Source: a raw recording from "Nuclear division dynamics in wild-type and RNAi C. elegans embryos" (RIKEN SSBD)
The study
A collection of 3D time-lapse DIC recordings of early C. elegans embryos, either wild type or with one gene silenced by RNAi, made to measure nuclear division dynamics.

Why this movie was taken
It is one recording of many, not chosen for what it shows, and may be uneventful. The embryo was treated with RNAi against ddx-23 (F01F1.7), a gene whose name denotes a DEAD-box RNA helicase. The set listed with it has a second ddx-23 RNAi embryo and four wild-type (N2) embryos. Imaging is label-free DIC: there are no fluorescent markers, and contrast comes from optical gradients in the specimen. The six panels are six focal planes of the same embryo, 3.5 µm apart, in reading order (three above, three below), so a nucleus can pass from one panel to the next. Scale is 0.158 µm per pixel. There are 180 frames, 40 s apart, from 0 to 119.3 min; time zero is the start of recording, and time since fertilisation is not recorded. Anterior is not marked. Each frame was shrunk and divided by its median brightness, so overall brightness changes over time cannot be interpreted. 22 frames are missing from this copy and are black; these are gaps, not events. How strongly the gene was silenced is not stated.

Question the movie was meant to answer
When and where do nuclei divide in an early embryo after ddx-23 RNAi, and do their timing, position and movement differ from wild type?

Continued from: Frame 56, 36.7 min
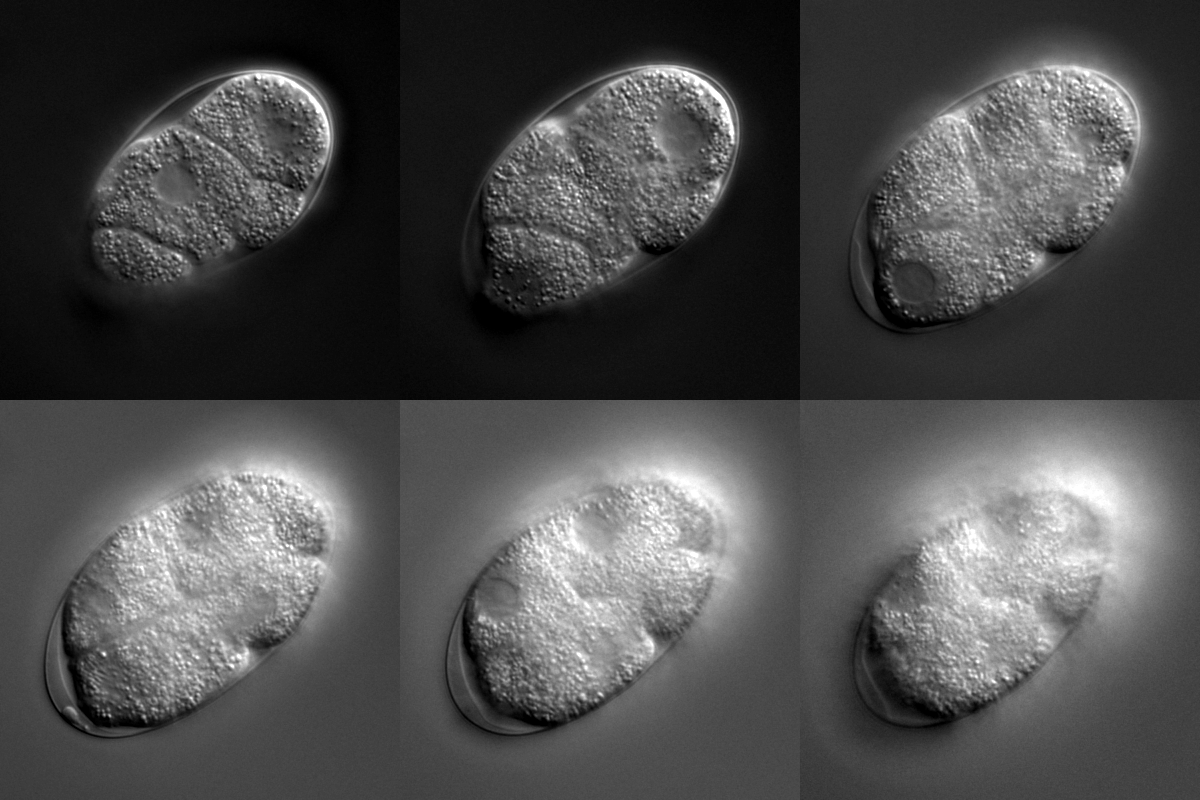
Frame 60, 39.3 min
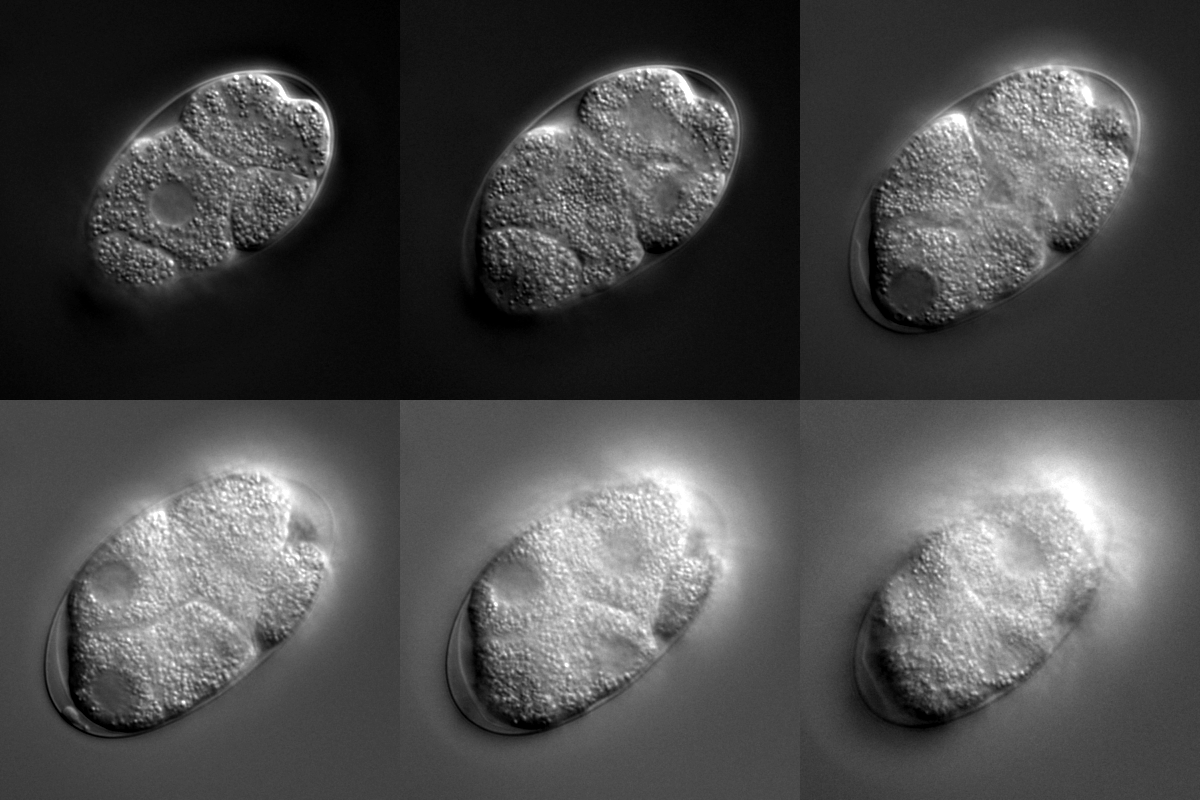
The embryo has completed EMS division and P2 is now cleaving, carrying it from seven cells toward eight. The notch of 36.7 min deepens on the ventral side, and EMS's daughters have re-formed nuclei by 38.7 min: E's in the shallower planes next to P2, MS's deeper and more anterior. The division was therefore tilted in depth.

P2's blurred clearing becomes an elongated granule-poor zone by 38.7 min, supporting envelope breakdown near 36.7 min and anaphase now. At 39.3 min a notch opens at its posterior surface, roughly 2.7 min after EMS's. The apparently smaller lobe lies beside E and is probably future P3; the larger, beside ABp's descendants, is probably C. That fits the P2 polarity reversal known in wild type, which places P3 against E, but no complete membrane is resolved yet.

The four AB granddaughters remain in interphase with crisp, enlarging nuclei. Division order still resembles wild type.

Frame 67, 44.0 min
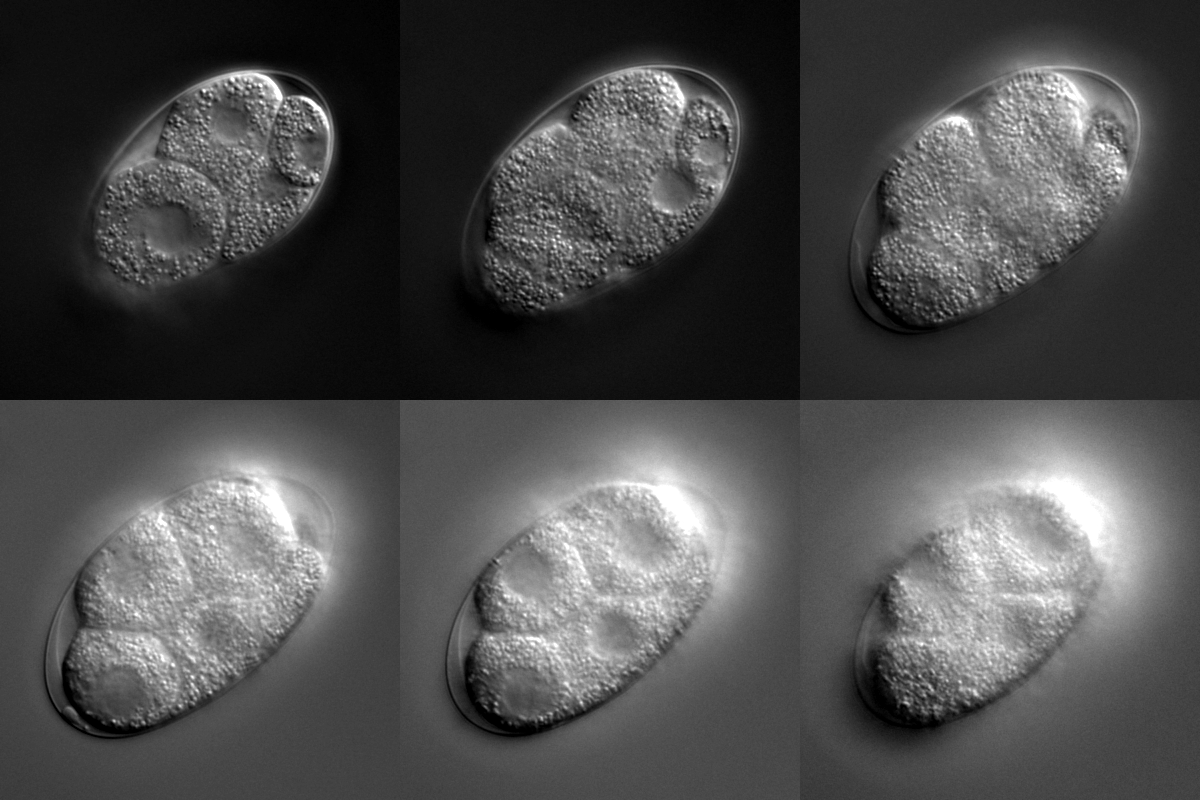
The embryo has reached the eight-cell stage: P2 has divided, and its four AB granddaughters are preparing for mitosis. By 40.7 min a membrane separates the small posterior cell beside E, probably P3, from the larger C, supporting the earlier assignment. C's nucleus is clear by 41.3 min and P3's by about 42.7 min; the latter grows into a small disc on the side facing E. The unequal size keeps the germline fate in the smaller cell, as in wild type.

The AB nuclei have swollen as interphase ends, and their cells are rounding, probably through rising cortical tension. The shallowest AB cell spreads anteriorly as its neighbour drops deeper, then gains an arched border by 43.3 min. At 44.0 min its nucleus is broad with a softer edge, suggesting late prophase; envelope breakdown is not certain. E and MS keep recognisable nuclei, so AB again leads. The AB cycle is already about 14 min from the preceding breakdown, with no evident ddx-23 timing defect.

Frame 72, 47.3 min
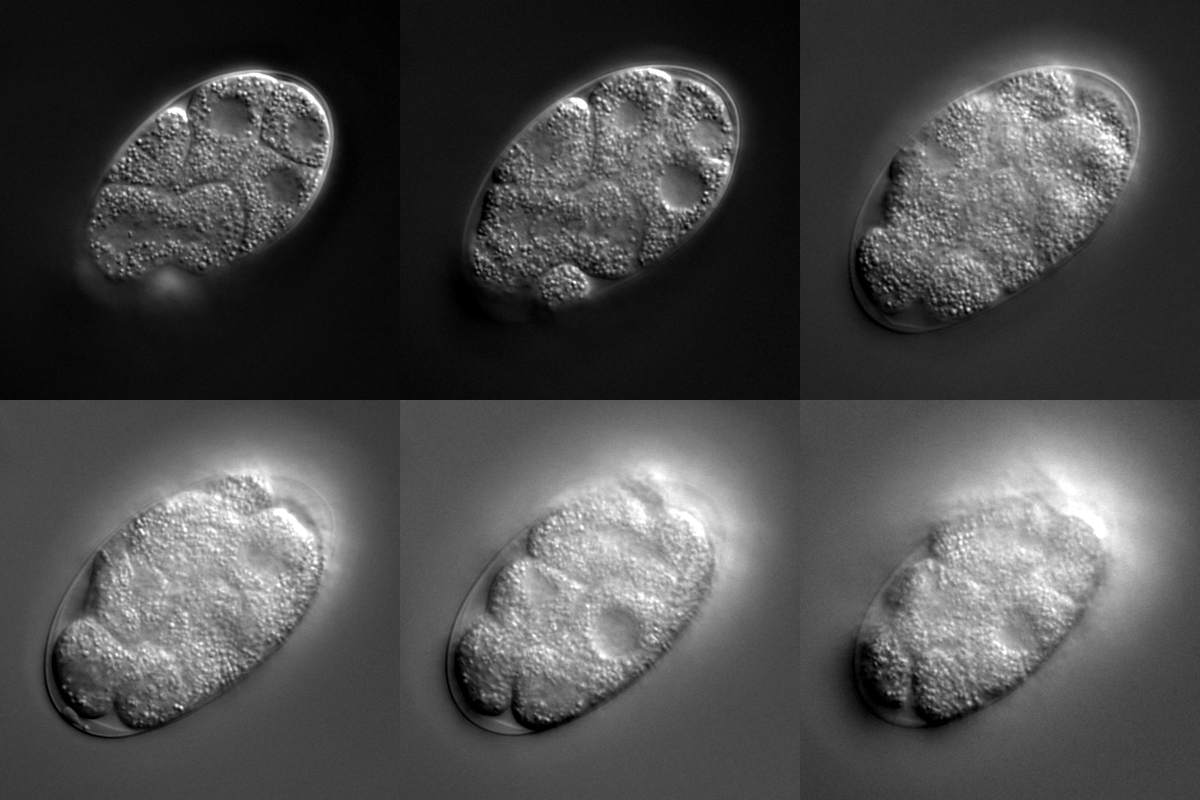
The four AB granddaughters have gone through mitosis almost together, starting the transition toward 12 cells while E, MS, C and P3 remain in interphase. The shallowest AB nucleus shrinks and loses its clear edge by 45.3 min, then becomes a granule-poor band by 46.0 min that keeps lengthening. This supports late prophase at 44.0 min and envelope breakdown soon after, about 15 min after the previous AB round.

The deeper anterior AB cell cleaves first in view: a slight indentation at 46.7 min becomes a deep cleft by 47.3 min, and one rounded daughter pushes ventrally into shallower planes. The shallowest cell is dumbbell-shaped, probably furrowing, though its neighbour's bulge may contribute to the waist. Among the ABp descendants, one appears to have divided obliquely in depth, sending a daughter up beside C with a small clearing. The other is elongated without a resolved furrow.

E and MS keep crisp, larger nuclei, so lineage-specific cycle lengths remain wild-type-like, with no evident ddx-23 delay.

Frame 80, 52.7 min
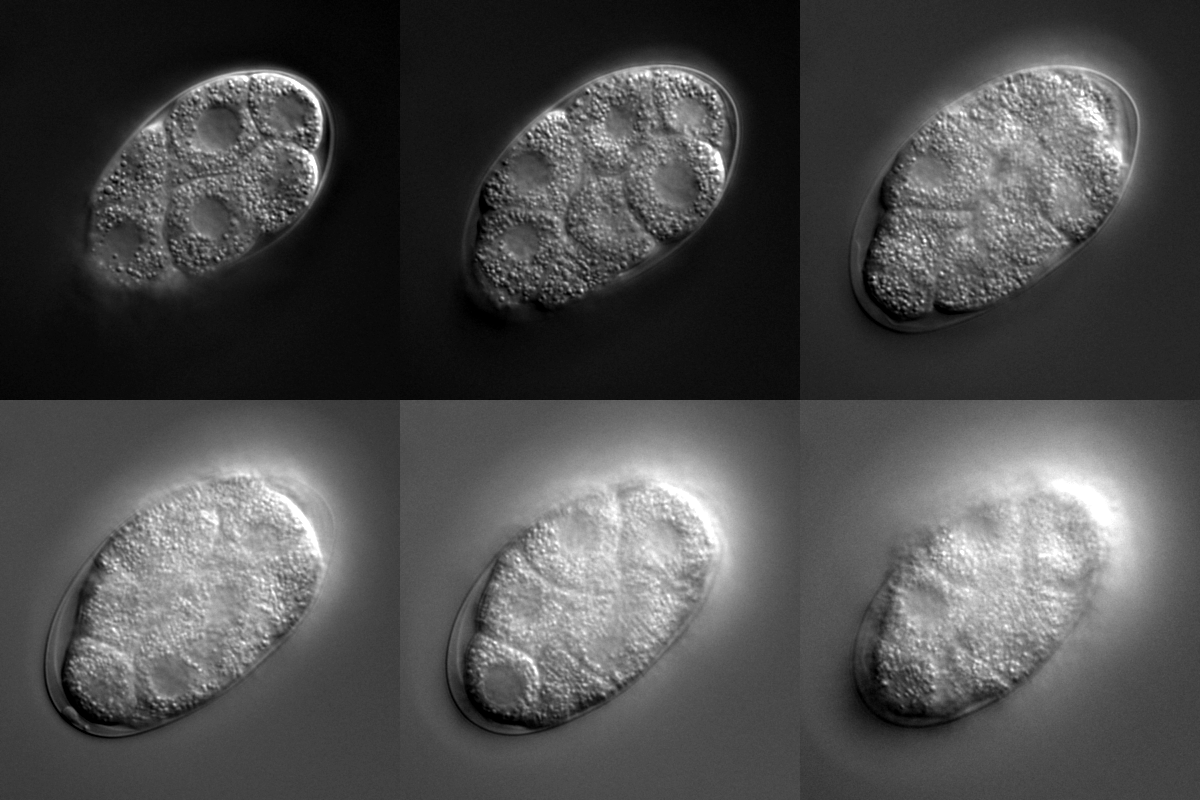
The embryo has reached about 12 cells: the AB round is complete, and mitosis is now passing to the EMS lineage. The shallowest AB cell finishes cleaving, and by 50.0 min its two daughters hold small, re-formed nuclei that enlarge by 52.7 min, probably through nuclear import. Nuclei also return in the other AB descendants, including the two at the anterior end. The bulging daughter leaves the shallower planes by about 50 min as its neighbours spread and contacts flatten, consistent with relaxation from mitotic rounding.

MS's nucleus remains distinct through 50.7 min but is lost into a vague, granule-poor region by 52.7 min. Its envelope has probably broken down, some 17 min after EMS's. E's cell is rounding and its broad nucleus has a softer edge, suggesting prophase just behind MS. C and P3 keep clear nuclei. This AB, then MS, then E order resembles wild type, with no clear ddx-23 timing defect.

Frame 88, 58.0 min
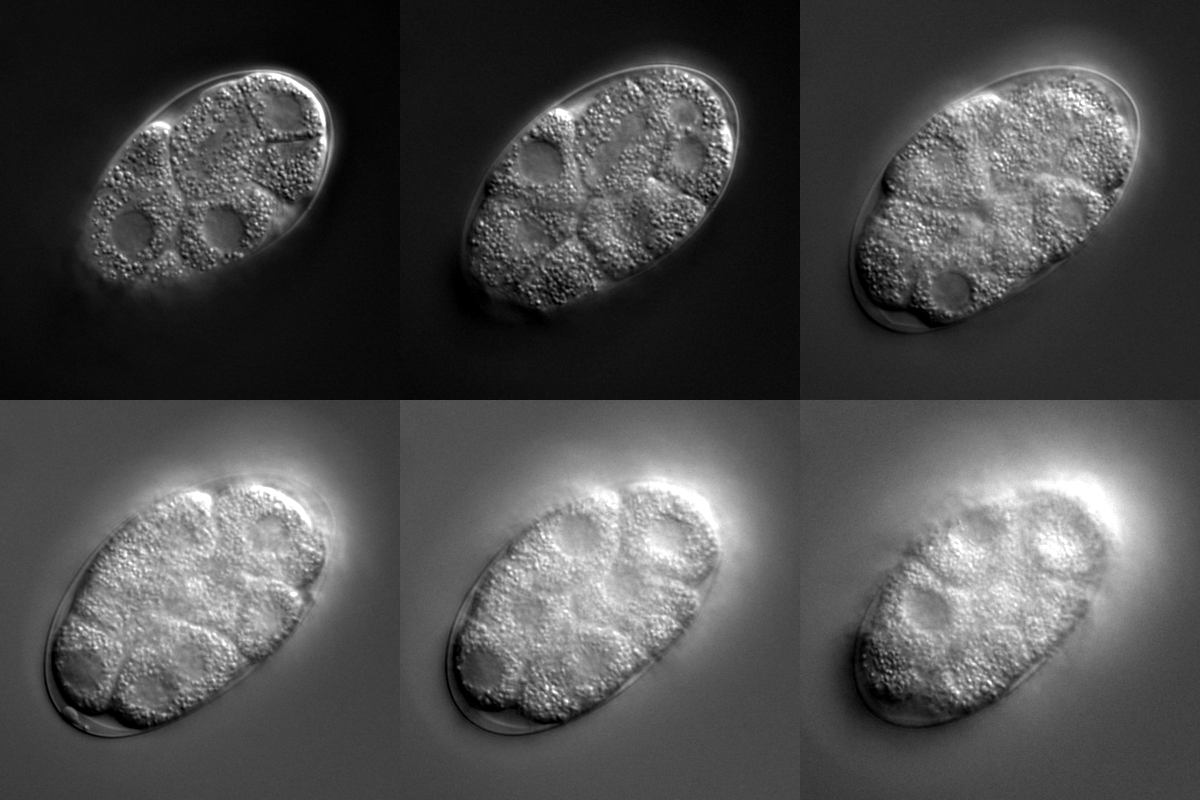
The embryo has moved from about 12 cells to probably 14 by dividing its EMS descendants, and C is now following. E loses its nuclear outline by 54.7 min and its cell splits obliquely in depth. By 58.0 min two re-formed nuclei flank its former position, one shallow beside P3 and one a plane deeper along the ventral side. MS bulges ventrally at 54.7–55.3 min, and a new nucleus lies there by 58.0 min, so it has probably divided too, though I cannot place its sister securely. The clefts around these cells shallow afterwards as mitotic rounding relaxes.

C's nucleus stays crisp until 55.3 min, softens by 57.3 min and becomes an elongated granule-poor zone by 58.0 min, indicating spindle formation about 21 min after P2's envelope breakdown. P3 retains its nucleus, while the AB nuclei enlarge.

This MS/E, then C, then P3 order resembles wild type. The E daughters' next cycle, which normally lengthens and depends on zygotic gene expression, may test a splicing defect more directly.

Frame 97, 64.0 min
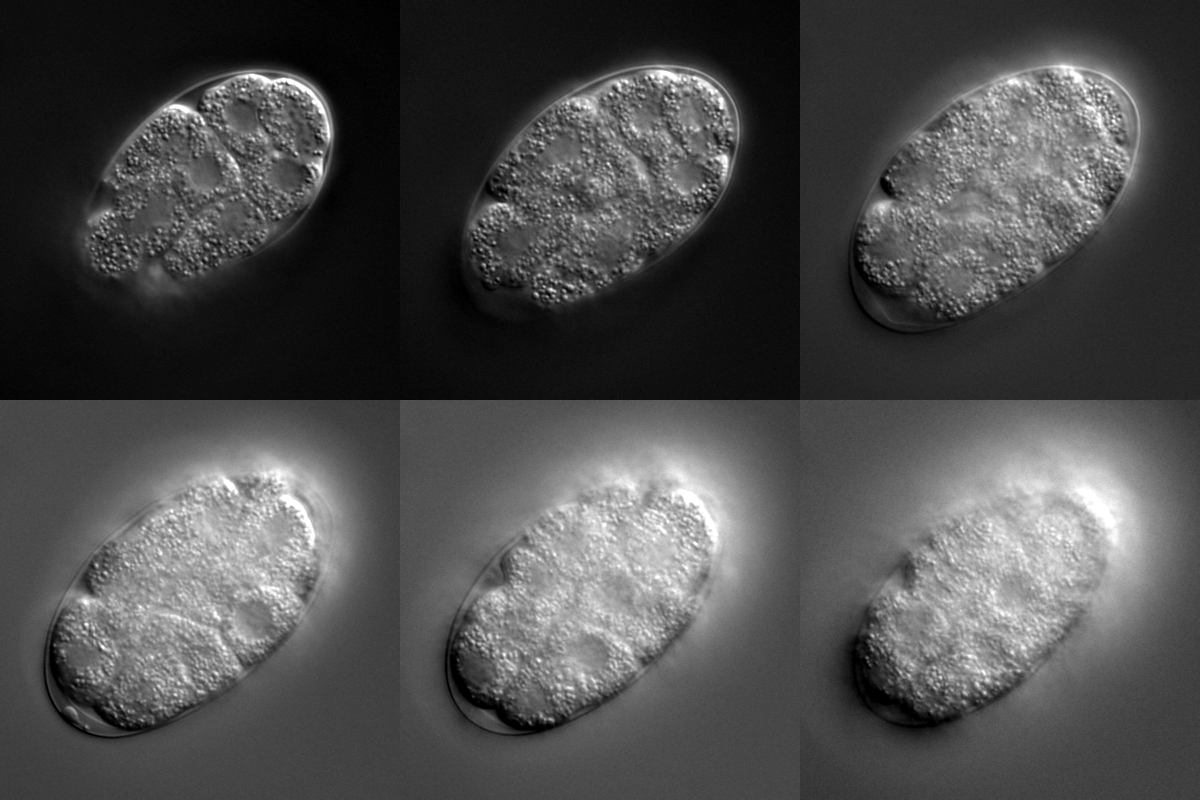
C has divided, giving about 15 cells, and the AB descendants are now entering their next mitosis nearly together, starting the transition toward about 24. C's elongated spindle zone at 58.0 min gives way to a new boundary across the cell at 58.7–60.0 min. By 64.0 min re-formed nuclei lie on either side, one posterior and one near the embryo's middle, probably Cp and Ca.

The AB nuclei stay large until about 62 min. The dorsal-anterior nucleus shifts deeper as neighbours crowd it. By 64.0 min most of these discs are lost, and the two shallow anterior cells hold elongated granule-poor zones, so envelopes probably broke down around 62–63 min and spindles are forming. That is about 17–18 min after the previous AB round, as in wild-type recordings; modest lengthening is normal as the lineage advances.

P3 seems to be joining them: its nucleus is crisp at 62.7 min and vague by 64.0 min, about 27 min after P2's breakdown, the slow cycle expected of the germline. The nuclei beside P3 and along the ventral side, probably E daughters, remain distinct. Their staying in interphase while AB divides fits wild type, with no clear ddx-23 defect yet.

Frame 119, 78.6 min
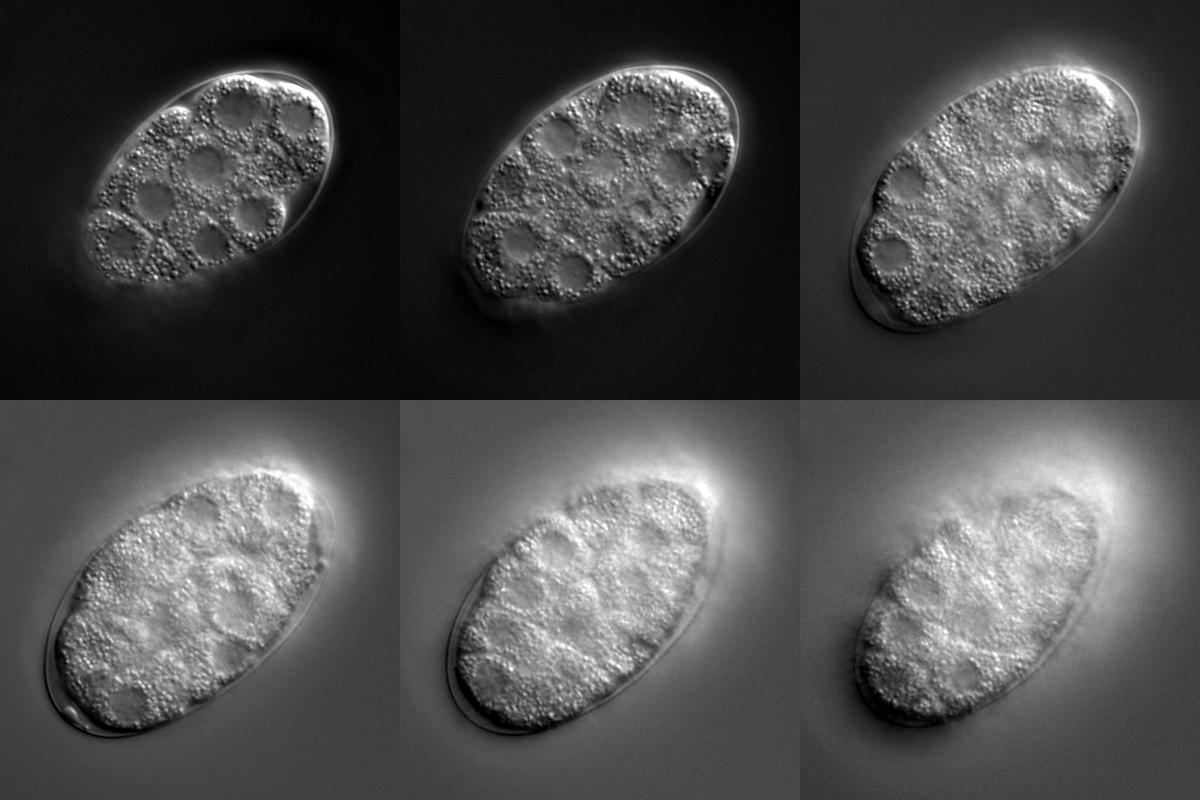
The embryo has completed the AB round begun near 62 min, P3 has divided, and the AB descendants are now in a longer interphase. New AB boundaries cross the former spindle zones by 66.6 min, with small nuclei already distinct in several cells; these enlarge into the crisp discs seen at 78.6 min, including a pair at the anterior end. About 16 min after envelope breakdown they show no clear re-entry into mitosis.

By 66.0 min a boundary divides P3 at the posterior end. The larger daughter is probably D, and the small rounded cell beside the posterior E daughter is probably P4, the future germline. The unequal size fits continued polarity in this lineage.

The MS descendants have probably divided too. A large, deep nucleus, crisp until 72.7 min, is gone from that position by 74.0 min, about 20 min after MS entered mitosis, and smaller nuclei lie nearby at 78.6 min.

This suggests roughly 24–26 cells. Both probable E daughters stay undivided, as expected from their gap phase. Gastrulation starts at the 26-cell stage in wild type (PMC3583717). Here the ventral-posterior cells draw back from the shell and the E nuclei shift inward by 2–3 µm, perhaps an early ingression movement. No ddx-23 defect is evident.

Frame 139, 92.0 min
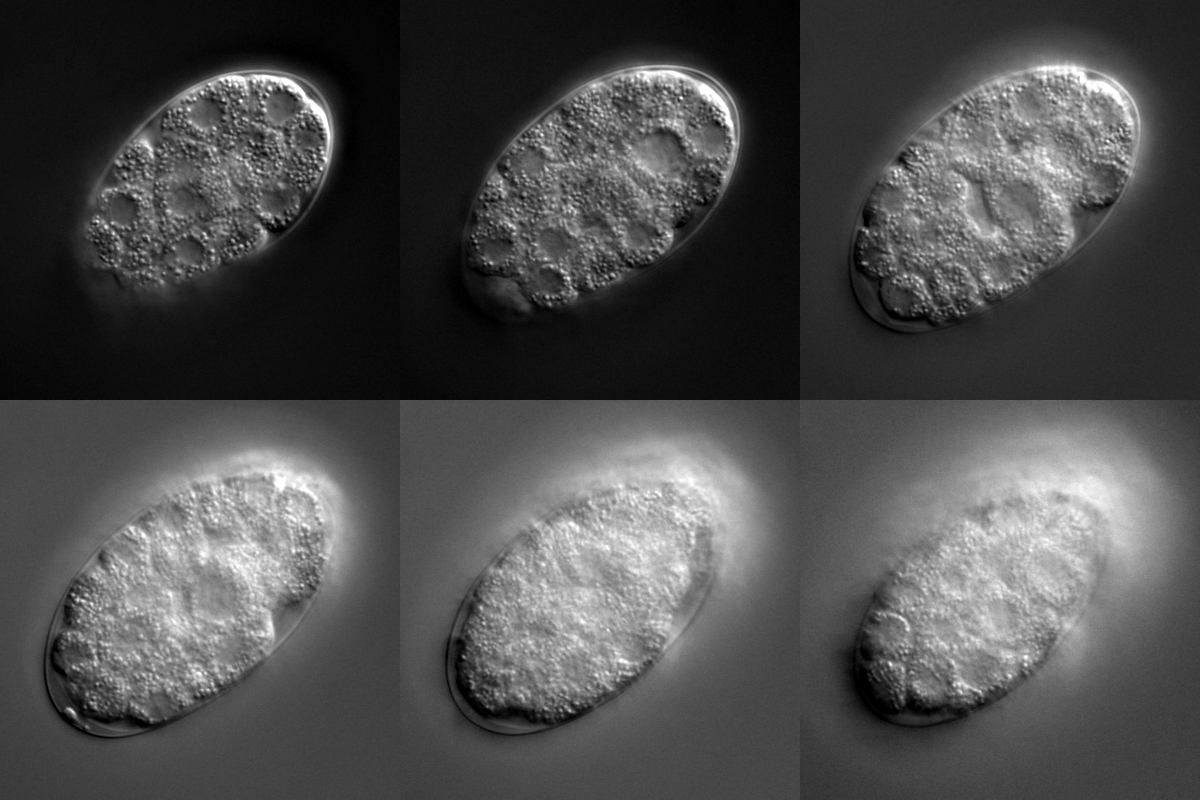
The AB descendants have gone through another nearly synchronous mitosis, ending their longer interphase and probably taking the embryo to about 40–46 cells. Both C daughters go first: their large dorsal nuclei soften at 80.6–81.3 min, two nearly parallel elongated spindle zones lie side by side at 82.0 min, and a cleft is open in the posterior one by 83.3 min. That is about 24 min after C's own breakdown, and the sisters' synchrony is typical of a shared lineage clock. The shallow AB nuclei fade by 87.3 min, while an anterior one stays crisp until then and is gone by 90.0 min. By 92.0 min smaller nuclei have re-formed in smaller, bulging cells. This AB cycle lasted roughly 23–26 min, a lengthening also seen in wild-type recordings.

Two large nuclei persist through this round toward the ventral-posterior interior. They are probably the E daughters, still undivided about 36 min after E divided, as their wild-type gap phase predicts. Both have moved inward from the ventral side by roughly 5–6 µm since about 67 min, so ingression is probably under way. A smooth cleft widens beside the deeper one at 90.0–92.0 min, probably blastocoel space. Its cell still seems to face the ventral gap, so internalisation looks incomplete. No ddx-23 timing defect is clear.

